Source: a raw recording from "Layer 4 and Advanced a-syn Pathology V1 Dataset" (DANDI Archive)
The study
Alpha-synuclein preformed fibrils, which seed Lewy-like aggregates, were injected into mouse primary visual cortex (V1), and neuronal calcium was imaged there in vivo: layer 4 at 3-6 months after injection, and an advanced stage of pathology in other mice.

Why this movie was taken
It is one of many raw recordings, not chosen for what it shows. It is a spontaneous activity run in live Scnn1a-Cre:GCaMP8s mouse 1151, 5 months after injection; the file does not say whether this mouse got fibrils or was a control. GCaMP8s, mainly in layer 4 excitatory neurons, brightens when they fire; it does not label aggregates. Two-photon imaging of one plane. Left: fluorescence, fixed contrast. Right: same field, dF/F above each pixel's 30th percentile in this clip, black 0% to white +90%; falls below baseline are not shown, fine speckle is noise and embossed edges are tissue motion. Raw rate 10 Hz, 4 frames averaged, so 0.4 s per frame and brief events are blurred; 150 frames, 0-59.6 s, from raw frames 291-890 of 3000. Resized, rigidly aligned (largest shift 1 px), smoothed; bleaching not corrected. Scale not recorded; view may be rotated or mirrored.

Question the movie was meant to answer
Without a presented grating stimulus, which cells in this field change in calcium signal, when, and how are those changes arranged in space and time?

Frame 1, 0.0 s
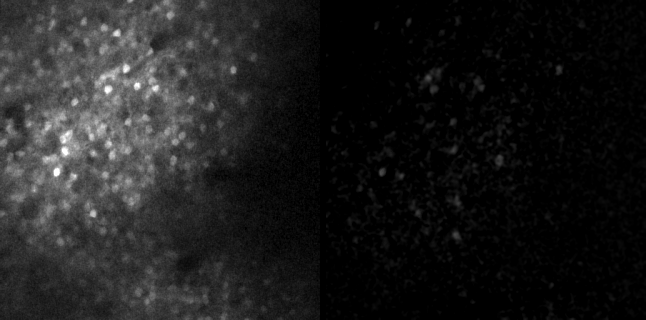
These are mainly layer 4 excitatory neurons of mouse primary visual cortex, packed as small round somata in neuropil made of their own and neighbouring processes. Layer 4 is known to receive visual thalamic input and relay it through recurrent local connections to other layers. When a neuron spikes, calcium enters through voltage-gated channels and binds GCaMP8s, which brightens quickly and fades as calcium is pumped out and buffered. With no grating shown, firing should reflect ongoing thalamic drive, recurrent input and arousal, so the recording asks which cells fire on their own and whether they fire together. Alpha-synuclein aggregates could disturb that balance, but this mouse's treatment is unknown and aggregates are unlabelled.

At the start the network is quiet. Only scattered somata sit modestly above their own baselines, including a small group in the upper part of the densely labelled region, one of the brightest cells farther down, and an isolated cell near its edge. No population-wide event is under way. Many bright somata show little dF/F, so their brightness probably reflects indicator level or resting calcium more than current firing. Dark gaps are probably vessels; the dim flank may hold fewer labelled cells or be poorly sampled, so its silence is uninformative.

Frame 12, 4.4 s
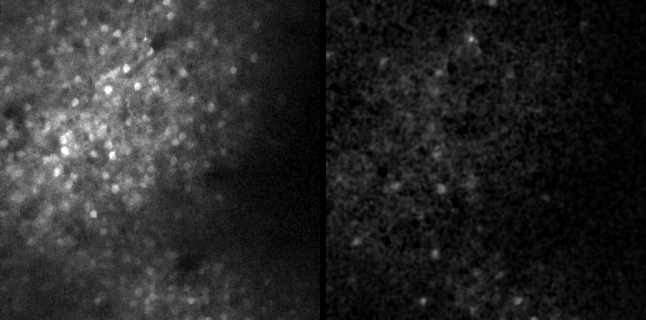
Over these seconds the layer 4 network moves from sparse firing, with a near-silent moment at 2.4 s, to a weak, widespread rise. The earlier active neurons do not simply continue. The bright cell low in the dense region fades and is below its own baseline by 4.4 s, while a soma below the centre is up from about 1.6 s and stays raised, suggesting repeated spiking or slow calcium clearance. A few more somata join late, including some in the separate lower patch, so the participants are scattered rather than clustered.

From 3.6 s the neuropil between somata also brightens across much of the labelled area. This is probably shared subthreshold or sparse activity in many dendrites and axons, perhaps with a change in arousal, which is not measured here. A slight focus shift could also contribute, since some bright cells dim as others appear. The tiny point beside the presumed vessel is smaller than a soma and may be a process moving into focus.

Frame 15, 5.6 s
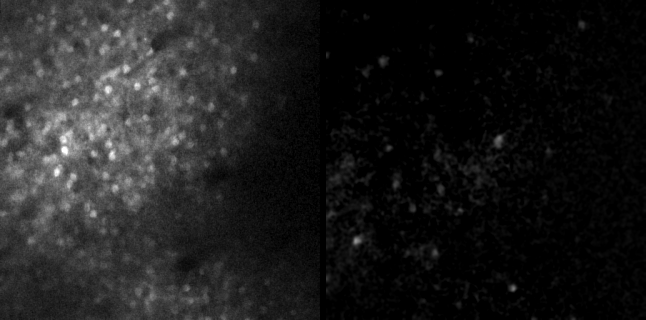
The widespread weak rise ends here, and only scattered layer 4 neurons stay up. Shared neuropil signal peaks at 4.8 s, has already halved in the upper labelled area by 5.2 s and is gone there at 5.6 s; below the centre and at the near flank it is still mostly up at 5.2 s and leaves a faint band.

A fall in common input over about 0.8 s could do this, since GCaMP8s decays quickly: in mouse V1 its median half-decay after a visual stimulus is about 0.14 s [PMC10060165]. Sideways movement is a poor explanation, because the tissue hardly shifts, and the presumed vessel gap dims only about as much as the tissue around it. A purely axial shift cannot be excluded. The tiny point beside the vessel fades along with the neuropil.

Individual somata follow their own courses. One low in the dense flank strengthens from 4.4 s and stays bright, one right of centre is clear by 5.2 s and persists as the neuropil falls, while the soma below the centre fades, consistent with calcium clearance. Such separate timing suggests sparse firing, not one synchronous burst.

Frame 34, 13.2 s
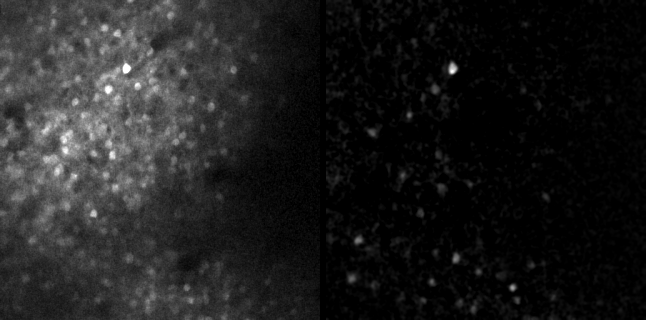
Layer 4 firing stays cell by cell, and a few neurons carry much of the signal. The soma in the separate lower patch, weak at 5.6 s, is intense by 6.8 s and remains so to 12.0 s. GCaMP8s decays faster than that, so repeated spiking probably sustains it until it weakens by 13.2 s. The low-flank soma also persists, while the one right of centre fades by 9.6 s.

Three nearby upper somata peak in turn: one from 6.8 to 9.6 s, its neighbour at 12.0 s after a first small rise at 9.6 s, and the third from 12.4 s, still strong at 13.2 s. They may share input, but three cells cannot establish a sequence.

Neuropil nearly falls silent around 8.4 to 8.8 s and again at 10.8 s, then rises across the field to a peak at 12.0 s and is mostly down by 12.8 s. The third upper soma doubles its signal, from about 29% to 62%, just after that peak and keeps it as the neuropil falls, so brief common drive may have helped to recruit it. Small axial movement remains possible: by 13.2 s several bright somata have dimmed as others appear, so the weak new lower cells are uncertain.

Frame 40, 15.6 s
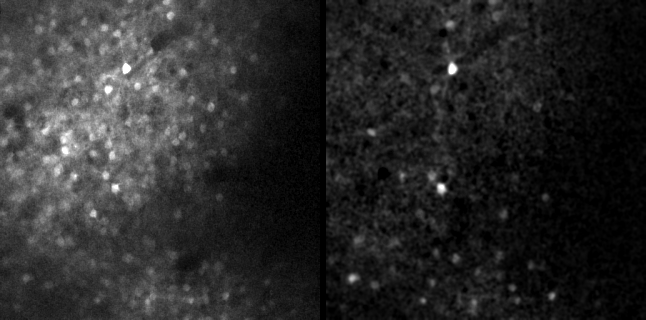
A shared rise returns to layer 4 after a lull, coinciding with stronger firing in a few neurons. Neuropil is almost silent from 14.0 to 14.8 s, then brightens across the dense region at 15.2 s and further at 15.6 s. Over those two frames the upper soma, which had dipped without going quiet, intensifies, and a weakly active soma below the centre becomes one of the brightest, joined at 15.6 s by a close neighbour. Common excitatory input, perhaps linked to arousal, could lift many processes slightly while pushing a few cells to spike more. Scattered dark, soma-sized gaps show that not all neurons join.

Movement probably contributes, given the streaked texture at 15.2 s, but the strongest somata hold their places while brightening, so their rise is better explained by firing. Faint lines above and below the upper soma may be its dendrites.

Lower cells keep separate timing: one near the edge strengthens by 14.8 s, another appears at 14.0 s and persists, and two others fade.

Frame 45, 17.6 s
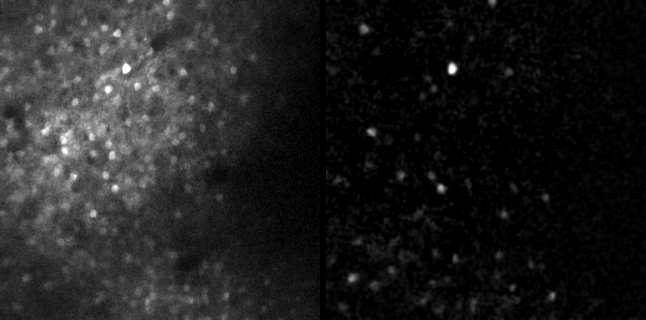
The shared rise subsides unevenly while individual layer 4 neurons follow slower courses. Neuropil is still raised at 16.0 s, falls at 16.4 s, partly recovers at 16.8 s and is nearly silent by 17.6 s, except for faint signal in the lower labelled area. Fluctuating common input or small axial movement could explain this.

The upper soma stays at the top of the dF/F range, so repeated spiking probably sustains it, though any change above that limit is hidden. At 16.0 s thin processes extend above and well below it, strengthening the dendrite reading. They are lost by 16.8 s while the soma stays bright, perhaps because thin processes clear calcium faster, or because they left focus.

The strong soma below the centre declines gradually, as expected if its firing tapers, since one brief burst should clear sooner. A cell in the far upper part of the dense region strengthens at 17.2 s and persists, while the low-edge soma and one on the flank remain active, so activity does not stop with the shared signal.

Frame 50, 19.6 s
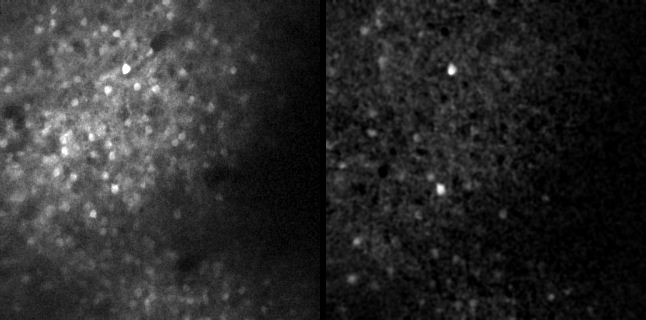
Layer 4 enters another shared rise, and some somata already active earlier fire more strongly with it. Neuropil is nearly silent at 18.0 s, brightens weakly at 18.4 s, is strongest over the upper near flank at 19.2 s, and covers most of the dense region by 19.6 s. Recruitment of common input could cause this. A tilt or axial shift could add to it, although the presumed vessel gap brightens in nearly the same proportion as its surroundings and so gives no sign of refocusing.

The soma below the centre reverses its decline, strengthening from 18.8 s to a peak near 19.2 s, which suggests renewed spiking. The low-flank soma, faded since about 16 s, also climbs back to about 40% by 19.2 s. The upper soma dips from 18.4 s but stays strong, while another flank soma fades after 18.4 s, so firing is not uniformly raised. One soma-sized hole in the dF/F overlies a well-labelled flank neuron, probably one that is quiet here compared with the rest of the clip.

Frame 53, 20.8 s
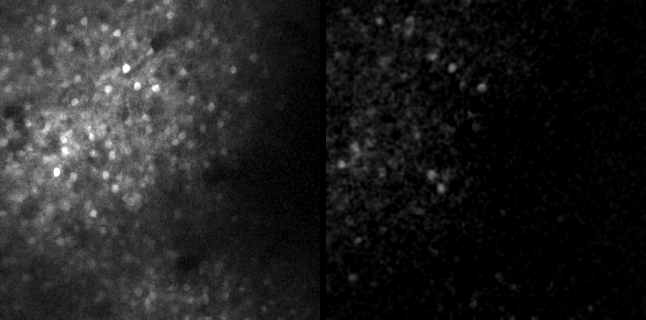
The shared rise recedes and the two strongest layer 4 neurons quieten while their neighbours join. The upper soma and the one below the centre drop from 20.0 s and decline through 20.8 s, as expected if spiking slows and calcium clears. At 20.0 s a soma beside the upper cell appears, and the close neighbour of the lower one strengthens; both persist at moderate levels. Shared local input might recruit such neighbours, but proximity alone does not show it.

Neuropil falls first on the sparsely labelled side, lingering mainly in the far and upper dense region by 20.8 s. This could be uneven loss of input or tissue tilt. The fine texture between somata also changes from 19.6 to 20.4 s and stays changed, so a small lasting shift in depth may have moved some cells into or out of the plane; new activity in fine processes could look similar.

The flank neuron that made the dF/F hole reaches about 18% above its baseline at 20.4 s. It had been at or below that baseline since 2.4 s, so it is probably leaving a long quiet spell.

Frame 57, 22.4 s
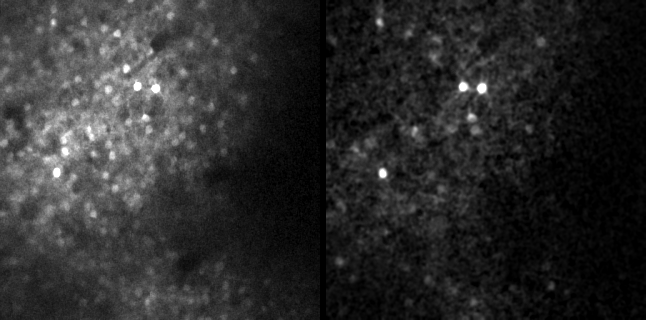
Layer 4 moves from a lull into a sharper shared rise, carried by a new set of strongly firing neurons. Neuropil is nearly silent at 21.2 s and streaked by slight sideways motion at 21.6 s. It then brightens at 22.0 s and again at 22.4 s, extending weakly into the sparsely labelled side.

Three somata reach the top of the dF/F range at 22.4 s. The flank neuron that earlier made the dF/F hole climbs from 14% at 21.6 s to 61% at 22.0 s, so it is capable of strong firing. One of an upper pair re-intensifies at 22.0 s, while its partner jumps from 15% within the last 0.4 s. Two cells just below the pair rise more modestly. Such large, fixed-position increases, far above the nearby neuropil, probably reflect spike bursts recruited by common drive. The texture between somata changes again at 22.0 to 22.4 s, so a depth shift may help to decide which cells are seen. Faint lines above the pair may be dendrites.

The two neurons active below the centre fade meanwhile relative to their surroundings, as does another upper soma, so the rise changes participants rather than lifting everyone.

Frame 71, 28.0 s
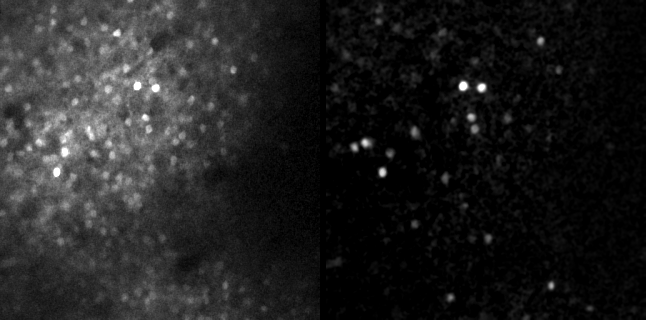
About a dozen layer 4 neurons fire strongly together during a prolonged shared rise, and the strongest of them outlast its collapse. The upper pair and the flank neuron remain at or near the top of the dF/F range for 5.6 s, with the flank cell weaker, near 70%, at 28.0 s. GCaMP8s normally clears faster, so repeated spiking probably sustains them, though unusually slow calcium handling is possible and the display ceiling hides variation.

Other neurons join at different times. The upper of the two cells below the pair is strong by 23.2 s and wavers before settling lower, while a soma at the far edge peaks near 24.0 s. Two neighbours near the flank neuron build from 24.4 s, one strongest at 26.0 s and the other at 27.2 s. A distant soma in the lower patch is also active by 24.4 s, so recruitment is not purely local.

Neuropil drops in the lower area by 23.2 s but stays raised by roughly 10 to 14% in the upper dense region until 27.6 s, then falls sharply at 28.0 s. Sustained common input could therefore drive much of this firing, but not explain it alone: the pair hardly dims when the neuropil goes, and the cells peak at different times.

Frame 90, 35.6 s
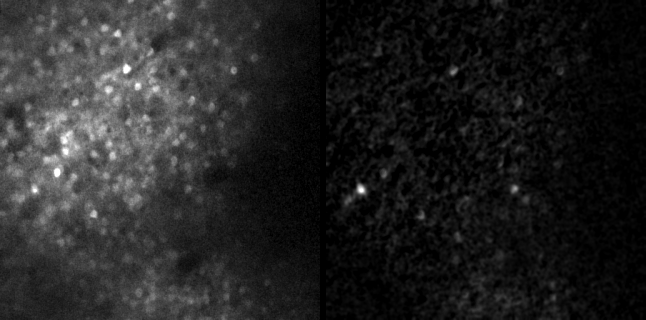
The sustained layer 4 activity winds down into the deepest lull so far, and a later shared rise recruits a different small set of neurons. The upper pair falls to half over about 2 s and is almost gone by 33.2 s. Such slow declines outlast ordinary GCaMP8s decay, so firing probably tapers rather than stopping at once.

A brief neuropil rise at 30.4 to 30.8 s, streaked by motion in its second frame, interrupts this. The pair keeps fading through it, whereas the flank neuron recovers from about 50% to 76%, suggesting renewed spiking, and only then fades slowly to a faint signal at 35.6 s. A shared rise therefore does not re-drive every recently active neuron. By 32.4 s neuropil and nearly all somata are silent.

Neuropil returns at 33.6 to 34.0 s, and a lower-flank soma climbs from 13% at 33.2 s to 72% at 34.0 s while a soma at the far side of the dense region reaches about 44%. Common input probably helps to recruit both, and they stay active when the neuropil falls again by 34.8 s. Recruitment is again scattered. The neuropil rise at 35.6 s is embossed, so movement probably contributes and weak new cells are uncertain.

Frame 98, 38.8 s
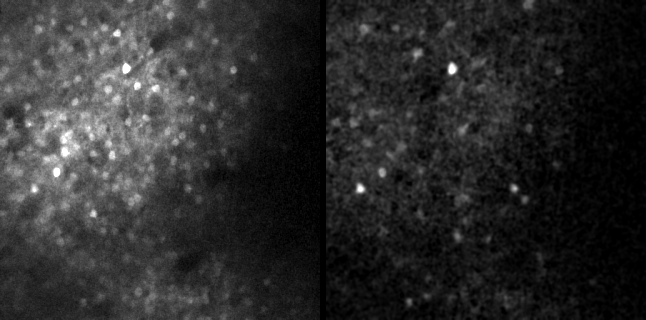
Layer 4 passes through another lull into a shared rise, during which one already weakly active neuron fires hard. Neuropil nearly falls silent at 36.8 s, is streaked by slight movement at 37.2 s, then brightens in the upper dense region at 37.6 s and across most of it by 38.8 s. A large upper soma, weakly raised since 34.0 s, climbs from 34% at 37.6 s to 85% at 38.4 s and brightens in place in the raw fluorescence. It is the same upper soma that fired strongly from 12.4 to 20.0 s, so a neuron active in an earlier episode is re-engaged. Such a steep, local increase suggests a spike burst, perhaps triggered as common excitatory input returns; a neighbour above it rises only moderately.

The lower-flank soma stays strong through lull and rise, dipping slightly around 36.8 s, so its probable repeated spiking does not depend on the shared signal. Its bright neighbour, the flank neuron that was strong from 22.4 s, strengthens again to about 50% by 38.8 s, and the adjacent pair at the far side of the dense region persists. Two central somata stand out at 36.8 s but fade by 37.2 s, so brief firing and a momentary focus shift are both possible.

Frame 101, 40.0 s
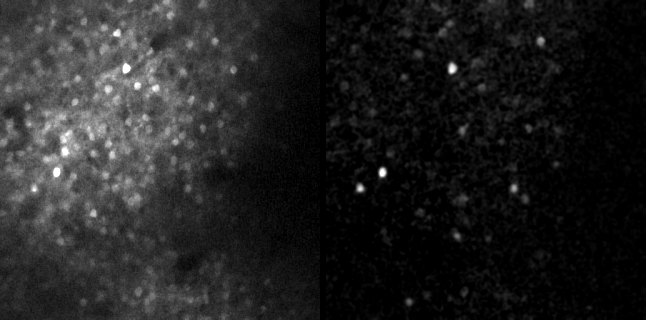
The shared layer 4 rise ends while a previously active neuron returns to strong firing, so the two signals separate again. Neuropil is still raised at 39.2 s, weakens at 39.6 s and is low by 40.0 s. Meanwhile the flank neuron beside the lower-flank soma, the one that dominated with the upper pair after 22.4 s, climbs in steps from 38.8 s to the top of the dF/F range by 39.6 s and holds there. This build-up during falling neuropil suggests accumulating spikes in that cell, and neuropil contamination cannot produce it. The lower-flank soma itself dims, from about 80% to 60%, so the neighbours do not rise and fall together; its firing is probably tapering.

The large upper soma remains near the display ceiling, consistent with continued spiking, and is slightly weaker by 40.0 s. A thin line reaching upward from it at 39.6 s is probably its dendrite, lost one frame later. A soma at the far upper edge stands out at 39.6 s and persists, while the far-side pair continues, so participants remain scattered.

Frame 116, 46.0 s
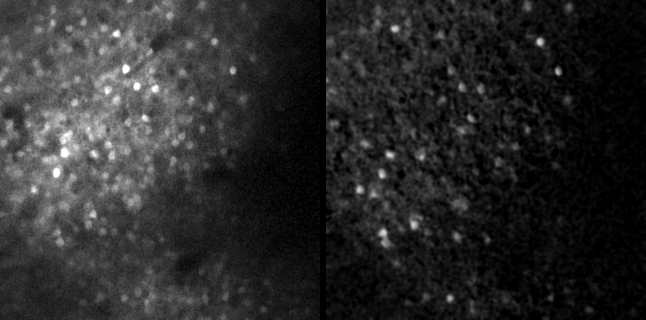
Layer 4 shifts from a few strongly firing neurons to many moderately active ones. The large upper soma fades from 40.8 s, and the flank neuron beside the lower-flank soma stays intense to 42.0 s before declining, probably as firing tapers. Two adjacent central somata rise together from 40.8 s: the stronger, one of the cells just below the upper pair that was active after 22.4 s, reaches the top of the dF/F range at 41.6 to 42.0 s, and its partner about 67%. Another soma in the far upper region fires strongly by 42.0 s. Neuropil is moderately raised while they climb and falls as they peak, so these look like spike bursts, perhaps recruited by shared input. The stronger central soma halves by 43.2 s, then holds near 50%.

After that lull, scattered somata join by 44.0 s, including both cells of the upper pair, below the large upper soma, and several on the flank, with only weak neuropil signal. Broad, modest recruitment by shared input could explain this. The lower-flank soma partly recovers, so its earlier decline was not lasting. Two lower cells strengthen by 46.0 s, as do two on the sparsely labelled side. The wider neuropil rise is already near its height at 45.6 s, before the embossing of 46.0 s, so movement is not its main cause.

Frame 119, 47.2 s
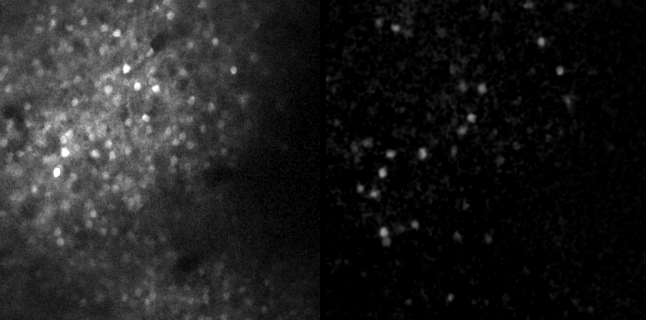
The shared layer 4 rise fades over about 1 s, but most of the moderately active neurons outlast it. Neuropil is still raised at 46.4 s, when the embossing has largely gone, so movement alone is a poor explanation for the whole rise. It falls first in the upper region and on the sparsely labelled side, lingers faintly around the flank at 46.8 s and is nearly silent by 47.2 s. Waning common input fits this staggered fall, and the tissue hardly shifts sideways as it happens.

Two neurons run against that fall: one among the central flank cells strengthens by 46.4 s and holds to 46.8 s, and so does one of the upper pair, while its partner weakens. These probably reflect continued spiking. Other flank cells, the two on the sparsely labelled side and the lower-patch soma decline gradually, consistent with tapering firing and calcium clearance. The broad, modest recruitment is therefore shrinking cell by cell, with no strong burst replacing it.

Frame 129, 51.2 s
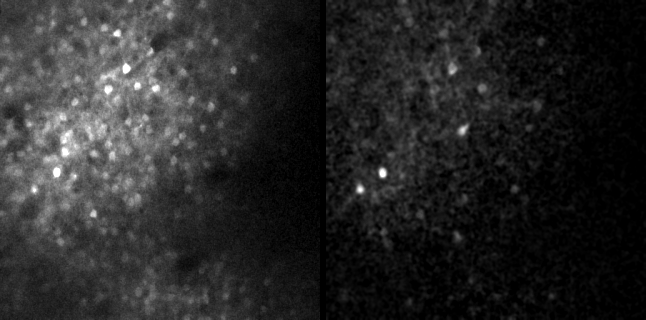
Broad recruitment contracts to a few layer 4 neurons, which then fire more strongly as a shared signal returns. Most moderately active flank, lower and sparsely labelled-side cells fade between 47.2 and 50.0 s, consistent with tapering firing and calcium clearance. Of a close central pair, the stronger member fades while its partner builds from 49.2 s and stays active through the neuropil lull at 50.0 s, so its signal is probably its own spiking.

The lower-flank soma, strong on its own from 34.0 s, brightens at 47.6 to 48.0 s, subsides, then surges again to about 75% by 51.2 s, suggesting two separate bursts. Its neighbour, the recurrently active flank neuron, holds a moderate level until 50.4 s and nears the top of the dF/F range with that second surge. Common excitation could drive both, though the first burst was not shared.

Neuropil rises weakly at 49.2 s, falls, and returns more strongly in the upper dense region at 50.8 to 51.2 s. The large upper soma rises with it, from about 28% to 53%. The tiny point beside the presumed vessel reappears faintly then with a crescent-shaped edge, so local movement near the vessel may contribute and that soma's rise is uncertain.

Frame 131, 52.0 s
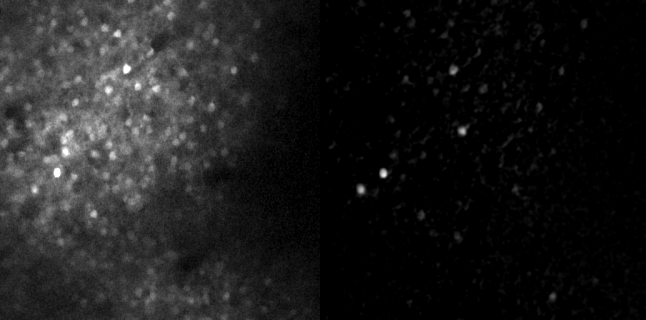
The shared layer 4 signal collapses within about 0.8 s, leaving the same few neurons active. Neuropil is already much reduced at 51.6 s and almost silent by 52.0 s, which could reflect waning common input. Fine, line-like edges across the field and the crescent still present beside the presumed vessel at 52.0 s show slight movement, but most of the drop comes before those edges appear.

The two flank somata hold near their peak through 51.6 s and weaken together by 52.0 s, each by about a third. This fits spiking that slows after their joint surge, with calcium starting to clear, but the movement may exaggerate the dip. The active member of the central pair also declines, more gradually.

The large upper soma holds at about 48% when the neuropil first drops and keeps about 60% of its peak at 52.0 s, so its rise now looks more like its own firing. A lower-patch soma becomes the clearest signal there at 52.0 s. It was already weakly raised before the neuropil fell, so this is probably modest continuing activity, not a new burst.

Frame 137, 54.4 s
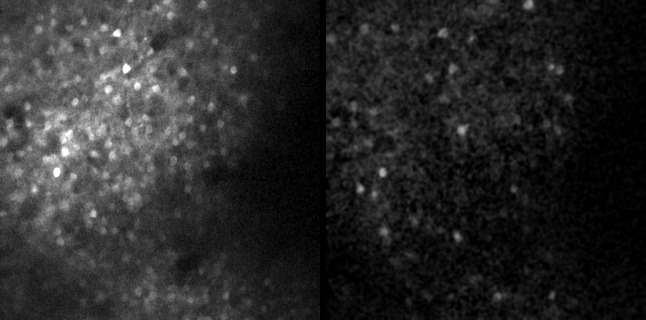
Layer 4 shifts from a few strongly firing neurons toward more numerous, weaker ones. The two flank somata decline gradually across the neuropil changes, the smaller ahead of its neighbour, and both are still visible at 54.4 s. This slow fading fits tapering spikes plus calcium clearance better than abrupt silence. The active central soma wavers but stays strong, and the large upper soma holds a moderate level, so both probably keep spiking.

Neuropil is nearly silent at 52.4 s, weakly raised from 52.8 to 53.6 s, lower at 54.0 s and up again at 54.4 s. Shared input could fluctuate this way, but the tiny point beside the presumed vessel returns during the rise, so focus probably contributes.

Recruitment is scattered: a far-upper-edge soma appears at 54.0 s and strengthens, a well-labelled upper soma brightens at 54.4 s, and a lower soma builds from 53.6 s. The lower-patch soma first noted at 52.0 s persists, favouring real activity, and a neighbour joins by 53.6 s.

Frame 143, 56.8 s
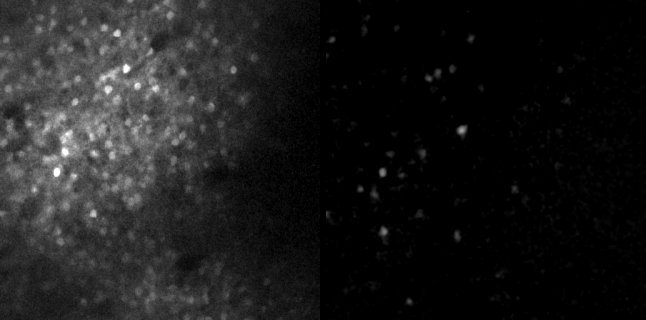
The largest shared rise so far crests and fades here, lifting several already active layer 4 neurons before individual firing again outlasts the common signal. Neuropil peaks at 54.8 s, at about 17% above baseline in the upper dense region, stays modestly raised to 56.0 s, then drops first on the sparsely labelled side and almost everywhere by 56.8 s. In that first frame the central soma jumps from 51 to 70%, the brightly labelled flank neuron from 55 to 78% and the large upper soma from 37 to 52%, more than the nearby neuropil gains. Common excitation that adds spikes in active cells could explain this. Waning input could end it, but the directional loss also fits tissue tilt. The tiny point beside the presumed vessel flares at 54.8 s and then fades over about 2 s, either a process with its own calcium signal or one passing through focus.

The central soma stays strong through the fall, so it probably keeps spiking. The flank neuron declines after its brief renewed firing, while a cell farther down the flank peaks later, near 56.0 s. In the upper region a third soma appears between two active ones at 56.4 s.

The far-upper-edge soma fades. The lower-patch neighbour noted at 54.4 s is lost by 54.8 s, so its participation was brief, and another cell there appears and persists.

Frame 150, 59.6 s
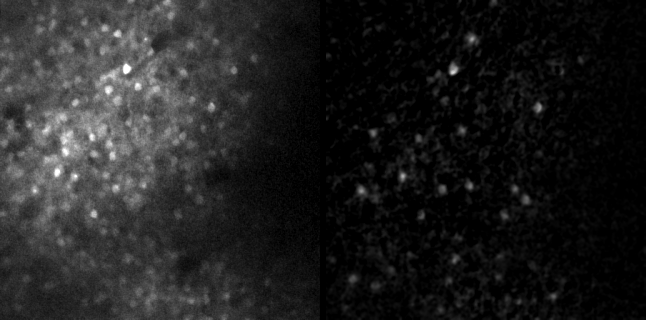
Layer 4 ends the clip by exchanging one scattered set of active neurons for another during a weak shared rise. Neuropil is low until 57.6 s, apart from faint lower signal, raised across the labelled area by 58.4 s, and weaker by 59.2 s. The rightmost of the three upper somata climbs from 58.4 s to about 57% at 59.2 s, also brightening in raw fluorescence, while its two neighbours fade. It is the same upper soma that fired strongly around 12.4 to 20.0 s and 38.0 to 42.0 s, so a recurrently active neuron joins again. A soma toward the sparsely labelled side rises sharply by 58.8 s, and the lower-flank soma recovers from about 20% to 44%. All three outlast the neuropil fall, so they are probably spiking, perhaps recruited by common input.

The central soma declines gradually and the brightly labelled flank soma drops to baseline, while several weaker cells appear together by 58.4 s and persist. That simultaneous swap could also reflect a focus shift: the texture between somata drifts back toward its appearance before 20 s. The streaks at 59.6 s come from slight movement. The tiny point beside the presumed vessel brightens at 57.2 s, before the neuropil, and persists through its fall, so its signal does not simply follow the shared rise.

